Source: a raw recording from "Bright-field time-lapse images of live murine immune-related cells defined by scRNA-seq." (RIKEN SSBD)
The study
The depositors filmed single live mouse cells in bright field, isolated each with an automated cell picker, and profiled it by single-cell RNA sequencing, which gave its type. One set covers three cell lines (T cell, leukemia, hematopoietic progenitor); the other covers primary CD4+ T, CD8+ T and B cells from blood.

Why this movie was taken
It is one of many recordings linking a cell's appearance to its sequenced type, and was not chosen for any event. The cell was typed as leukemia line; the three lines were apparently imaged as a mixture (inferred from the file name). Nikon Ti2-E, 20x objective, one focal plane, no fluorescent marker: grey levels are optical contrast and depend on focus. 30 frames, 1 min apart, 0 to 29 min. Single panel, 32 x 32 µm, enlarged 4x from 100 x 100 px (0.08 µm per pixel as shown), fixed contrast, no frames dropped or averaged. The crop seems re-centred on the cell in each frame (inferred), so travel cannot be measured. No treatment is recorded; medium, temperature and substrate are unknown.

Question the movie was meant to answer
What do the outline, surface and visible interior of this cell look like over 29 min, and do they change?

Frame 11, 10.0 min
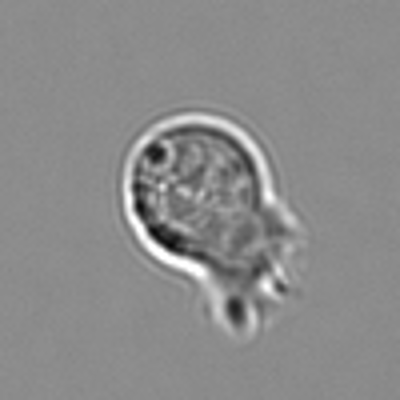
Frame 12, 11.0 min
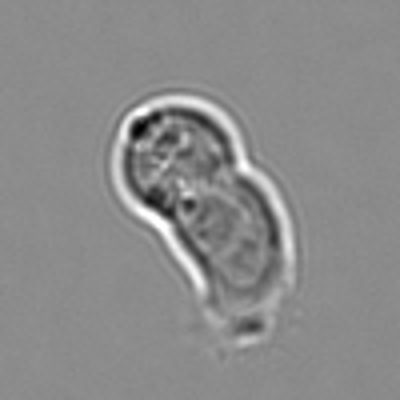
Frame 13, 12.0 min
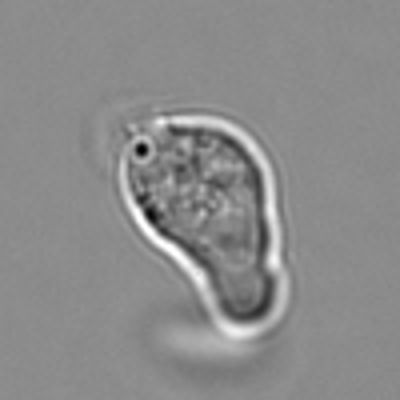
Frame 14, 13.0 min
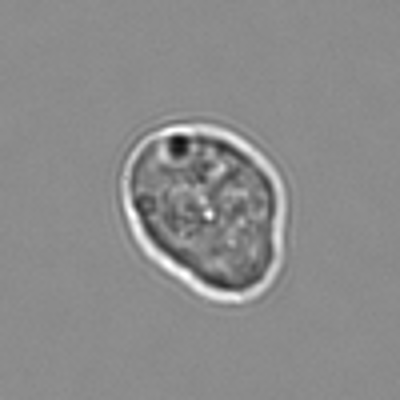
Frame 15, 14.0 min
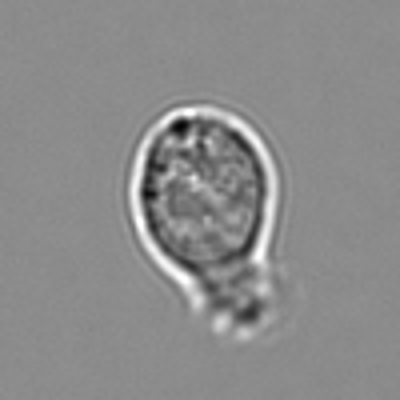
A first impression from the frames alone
From 10 min every main front forms roughly opposite the same inclusion, even after complete rounding; before that the front was unlocked. Seen: the main fronts at 10-12, 14, 17-18, 20-24, 26 and 28-29 min all lie about 150 to 180 degrees round from the largest inclusion, although the outline was smooth and round at 9 and 16 min. Earlier, the front formed beside the inclusion (1-4 min), then nearly opposite it (6 min), then with the inclusion at the base of the taper (7 min). The cell therefore seems to pass from a wandering regime to a locked one at about 9-10 min. Inference: an internal or cortical cue outlives the visible front. The inclusion may be only a passenger, since it slid about 3.5 µm along the margin at 28-29 min while the front moved little. Fronts in one cell are not independent events.

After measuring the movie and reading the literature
Leukemia cell's dense rear stays opposite its front
From 10 minutes on, one crawling leukemia cell pushed out roughly opposite a dark granule in all 19 scored frames, as expected for an ordinary front-to-back axis; but those frames contain only one clear rounding and one turn, and a fixed direction in the picture explains minutes 10-23 just as well.

What cannot be tested comes first: no marker shows which end is the rear, travel is lost by re-centring, and there is one clear rounding in one cell. The one coupling test possible in the long late stretch went against the inclusion adding information.

The geometry is real. From 10 min the front lies at least 135 degrees from the dark inclusion in 19 of 19 scored frames (median 163), or 17-18 of 19 with no front set by eye. Before that it was under 90 degrees in 7 of 9 frames.

What changed was the front. The inclusion stayed at 109-173 degrees through frame 24 while mean front direction went from 158 to 294: a cell that reversed, then persisted. During 10-23 min a constant direction predicts the front slightly better than the inclusion (9.8 against 12.2 degrees; same order). At 24-29 min front and inclusion turned the same way by 79 and 102 degrees, but without step-by-step correlation, and one automatic measure loses the advantage.

The best reading is ordinary leukocyte polarity with dense cytoplasm carried at the back. Two of three other leukemia cells carry a dark knob mostly opposite their fronts (25 of 30 and 7 of 13 frames). One of them once extended a pale lobe on the knob side, so opposition is a tendency. The knob looks like a uropod; that is inference. Lysosomes gather in uropods, spherical CLL cells can retain polarised surface proteins, and strongly polarised HL60 cells resist reversal. A hidden axis surviving rounding is expected. The inclusion's causal role is unsupported: fronts grew beside it early, it slid about 2.7 um in the last minute while the front moved 10 degrees, and at frame 19 a larger dark body sat 49 degrees from the front.

A shared picture-frame cue may contribute: dense rears point to 134, 120 and 118 degrees in three cells on three plates. It cannot be the whole story, since this cell pointed elsewhere early and late.

Could processing have produced it? Re-centring shifts but should not rotate the image, and enlargement is uniform, so angles survive. No frames were averaged or dropped. One focal plane can hide protrusions above or below, making 'round' and 'main front' plane-dependent; one-minute sampling leaves inclusion identity inferred; and a 29-min excerpt can make one reversal look like a change of regime.

The record reports none of this and no source paper was found. Nearest known is polarised surface protein on spherical CLL cells. New here is one label-free example.

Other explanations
1. Shared picture-frame cue (flow, stage motion, tether, well geometry), about 20% as main cause, possibly contributory. For: rear means 134 deg here (frames 11-25), 120 in plate5_37, 118 in plate13_76; fronts 296, 303, 282; 3 of 3 measurable leukemia cells, three plates; fixed direction predicts frames 11-24 slightly better. Against: front at 140-173 deg in frames 1-5 and about 36 by frame 30. Noticed after seeing the data; flow and camera orientation unrecorded.
2. A specific cue at or marked by the inclusion (centrosome, ERM cap) that chooses each front, about 8%. For: late opposition, the turn. Against: fronts beside it early, slip along the margin, no step coupling.
3. Geometry or coincidence (persistent front excludes organelles; boundary chosen afterwards; autocorrelated frames), about 7% alone. For: few independent events. Against: one co-turn, sister cells.
4. Whole-cell rolling in the final turn: untested.

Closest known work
Nearest: PMC7010256 (passages opened): CLL cells; some spherical cells keep polarised CD50 and CXCR4. Same: leukemia, polarity without shape asymmetry. Differs: stained markers, human, the next front is not followed. Left as new: only a label-free, single-cell example where the front after one clear rounding again lies opposite a dark body.
PMC8595366 (passages opened): HL60; strong rear refractory, weakly polarised cells reverse; cites ERM-dependent directional memory but finds myosin II/RhoA dominant. Differs: channels, optogenetics, no rounding or inclusion.
PMC8184920 (passages opened): lysosomes at the uropod of motile dendritic cells. Differs: fluorescent identity, other cell type.
PMC2808253 (passages opened): microtubules and Rho/ROCK set stable uropod versus blebbing with frequent turning in leukemic T cells. Differs: drug-induced.
PMC4197085 (passages opened): MTOC shifts front to back of the nucleus in medaka leukocytes, so an organelle need not stay at the rear.
PMC13503823 (abstract only): endo-lysosomes at the T-cell uropod.

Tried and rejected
Automatic darkest-spot tracking jumped to dark margin crescents; seeded refinement used instead. Unsupervised protrusion angles failed at frames 10, 14, 17, 23, 25, 26; cross-checked with bulge and farthest-edge measures. The bulge measure gave 99 deg at frame 21 and 134 at frame 23. Polar texture correlation recovered a +30 deg control (0.86) but only 0.15-0.44 on real pairs. Search for flow orientation of leukocytes returned nothing relevant.

